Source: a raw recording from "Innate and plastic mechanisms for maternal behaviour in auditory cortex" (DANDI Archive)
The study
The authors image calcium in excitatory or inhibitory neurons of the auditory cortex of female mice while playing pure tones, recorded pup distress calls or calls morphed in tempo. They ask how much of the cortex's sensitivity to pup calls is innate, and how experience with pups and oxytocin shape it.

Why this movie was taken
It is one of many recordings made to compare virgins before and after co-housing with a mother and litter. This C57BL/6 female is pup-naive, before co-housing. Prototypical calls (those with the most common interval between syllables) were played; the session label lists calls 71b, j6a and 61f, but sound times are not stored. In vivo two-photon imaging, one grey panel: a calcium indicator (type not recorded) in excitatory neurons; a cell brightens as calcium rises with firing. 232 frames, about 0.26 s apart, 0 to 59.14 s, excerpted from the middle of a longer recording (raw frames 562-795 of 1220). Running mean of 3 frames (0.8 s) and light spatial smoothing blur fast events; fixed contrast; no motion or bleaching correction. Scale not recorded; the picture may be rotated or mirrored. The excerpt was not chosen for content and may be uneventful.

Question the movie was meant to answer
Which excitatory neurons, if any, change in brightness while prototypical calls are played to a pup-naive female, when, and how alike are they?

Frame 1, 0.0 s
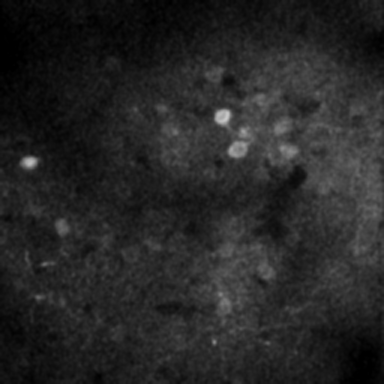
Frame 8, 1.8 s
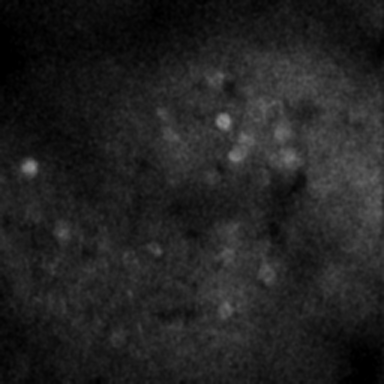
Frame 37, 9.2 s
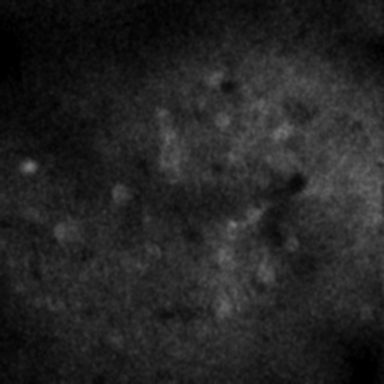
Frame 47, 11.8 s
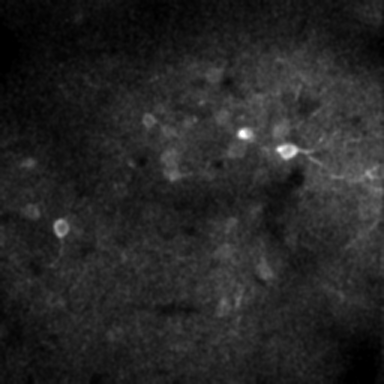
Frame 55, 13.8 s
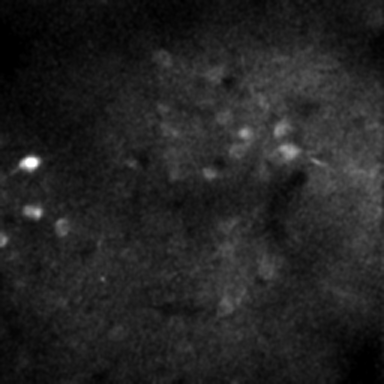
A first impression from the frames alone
An ordered sequence recurs about every 10 s: neuropil, small neuron, pair's lower neuron. Frames: the small neuron is bright near 0.8, 11-12, 21.8, 41.7-42.2 and 51.5-52.2 s. The pair's lower neuron joins or follows at 11.8, 22.0, 52.2 s and weakly at 42 s. My earlier measurements put neuropil peaks near 10.8, 20.5, 31.0, 41.2 and 51.7 s. Knowledge: population input raises the summed signal of dendrites and axons, and individual cells follow at their own latency. Inference: a timed external input such as playback, or a slow internal or arousal rhythm, drives a small fixed subset in a pup-naive female. Sound times are absent, so calls are not established as the cause.

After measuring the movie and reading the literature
One cell brightens with a 10-second playback clock
In a pup-naive mouse's auditory cortex, the background glow and one small neuron brighten about every 10.24 seconds; the same cell keeps this 40-frame timing in a second recording, and background timing in other mice agrees more weakly, so sounds played on a timer are the likeliest cause, although no sound log or silent control could confirm it.

The decisive controls, a playback log, a silent block and tones, do not exist here, so the cause is inferred. What can be tested is timing: cortex driven by sounds on a timer should keep that timer, and an internal rhythm need not.

The recurrence is real. Neuropil rises in 5 of 5 fully covered cycles, 10.24 s apart, with smaller off-cycle peaks too. The small neuron exceeds its off-phase maximum in 5 of 5, once weakly, at 31 s, when the field was blurred. Its half-rise varies by about one frame. In-plane motion and focus proxies leave this cell nearly unchanged, but absorb about a third of the neuropil effect, so defocus may contribute there.

The strongest evidence for a clock is the same cell in the mouse's other baseline recording: 6 of 6 trials above the off-phase maximum, one weakly, with onsets at phases 3 to 4 of a 40-frame cycle counted in raw frames. At the start of retrieval, the probable same cell responds in 3 of 6. Neuropil supports this more weakly. With the 40-frame period fixed from this movie, the other five agree in phase (p 0.026, 0.034), as do the three other mice alone (p 0.001). Individually 3 of 5 reach p<0.05; 100 and 862 do not. Forty ranks first of 150 periods, but after correction for the scan the agreement is mostly not significant (p 0.12 to 0.39; 0.047 with one movie per mouse). Recording lengths fit 30 and 50 trials of 40 frames plus 20 (inference). I commit to a timed external event, most likely the calls, at about 90% and 83%.

The ordered sequence is only partly there. The pair's lower neuron follows the small cell in 4 of 5 cycles, once weakly, the upper in 2 of 5, and the pair's part does not repeat in the two other recordings of this mouse. Neuropil leads in 5 of 5 but at scattered times. The 3-frame running mean blurs lags near one frame, so fine order could be an averaging effect; excerpting cannot create a phase shared in raw frames. Only 4 of 56 cells lock, no more than chance, so a "fixed subset" is shown for one cell.

Call-evoked excitatory activity in naive females is the source study's topic, though the paper could not be opened. The nearest opened paper, PMC5830453, already describes sparse pup-call neurons, and neuropil rising before cell bodies is known in striatum. What remains is one cell's reliability before pup experience, and a likely way to recover trial times.

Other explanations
1. Intrinsic ~0.1 Hz or arousal rhythm: would not hold one raw-frame phase for the same cell in two separate recordings, or across mice. Checks speak against it. About 4%; may add off-cycle peaks and ramps.

2. Motion or focus: in-plane shift reaches about 10 px. Speed is not phase-locked (p 0.16-0.65), nor is correlation to the reference image (p 0.21-0.95), but sharpness is, in 3 of 6 movies, and the proxies absorb about a third of the neuropil effect here. They barely change the small cell in this movie (78 to 71) or in 95 (53 to 51). About 4% as sole cause; a partial contribution to the neuropil is open.

3. Acquisition-locked brightness artefact (laser, light leak): would not give one cell large, trial-varying transients (24-145) with calcium-like decay beside unresponsive cells. About 2%.

4. Timed non-call cue (speaker click, startle, arousal to any sound): not excluded; about 7%, within the 90%.

5. Chance for one hand-picked cell: its repeat at the predicted phase in 95 argues against.

6. Fixed neuropil-to-small-to-pair circuit order: not established; lags are mostly about 1 frame under a 3-frame running mean, and the pair's part does not repeat in 95 or 100 (possibly a different depth).

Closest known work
Nearest opened: PMC5830453 (passages): auditory cortex neurons tagged by pup calls in naive and mother mice; A1 responses described as sparse. Same: sparse call-related neurons, naive females included. Differs: tagging and patch recording, no imaging of one cell across sessions. Left as new: only one cell's repeat in two or three recordings of one mouse, and a trial clock inferred from frame number.

Source PMC7677212: not openable; abstract in the record, same data and topic.

PMC6338468 (opened, passages): striatal cholinergic neuropil calcium starts rising about 2 s before somatic events. Same order; different region, freely moving mice, not sound-timed.

PMC7459331 (opened, passages): about 5% of layer 2/3 neurons respond reliably to a trained sound; there, such bursts are largely absent without training.

PMC13321355 (opened, passages): its introduction says naive virgins lack time-locked call activity in left A1; possible tension, but side, area and sound identity are not established here.

PMC8387235 (opened, passages): call responses in auditory cortex grow during co-housing; no cell-level match.

Abstracts only: PMC2214813 (sparse awake responses), PMC9347310 (stability across days).

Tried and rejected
- Correcting the period scan for 150 periods: not significant except with one movie per mouse; the claim of a common clock was narrowed accordingly.
- Axial proxies: sharpness is trial-locked in 3 of 6 movies; after regression the neuropil stays p<0.05 in 94, 95, 161 and 749, but not in 100 (0.095) or 862 (0.216).
- Autocorrelation alone in the other movies gives no clean 10 s peak.
- Pooled onsets of detected cells: no lock here; p<0.05 in four other movies but at inconsistent phases, so not used as support.
- Locked-cell counts never exceed the shift null in any of 6 movies.
- Cell identity in 100 rests on position after an offset of about 10 px; that movie has off-phase events at 14 and 31, and the cell's own best period there is not 40.
- The first run of the evoked test crashed and was rerun.

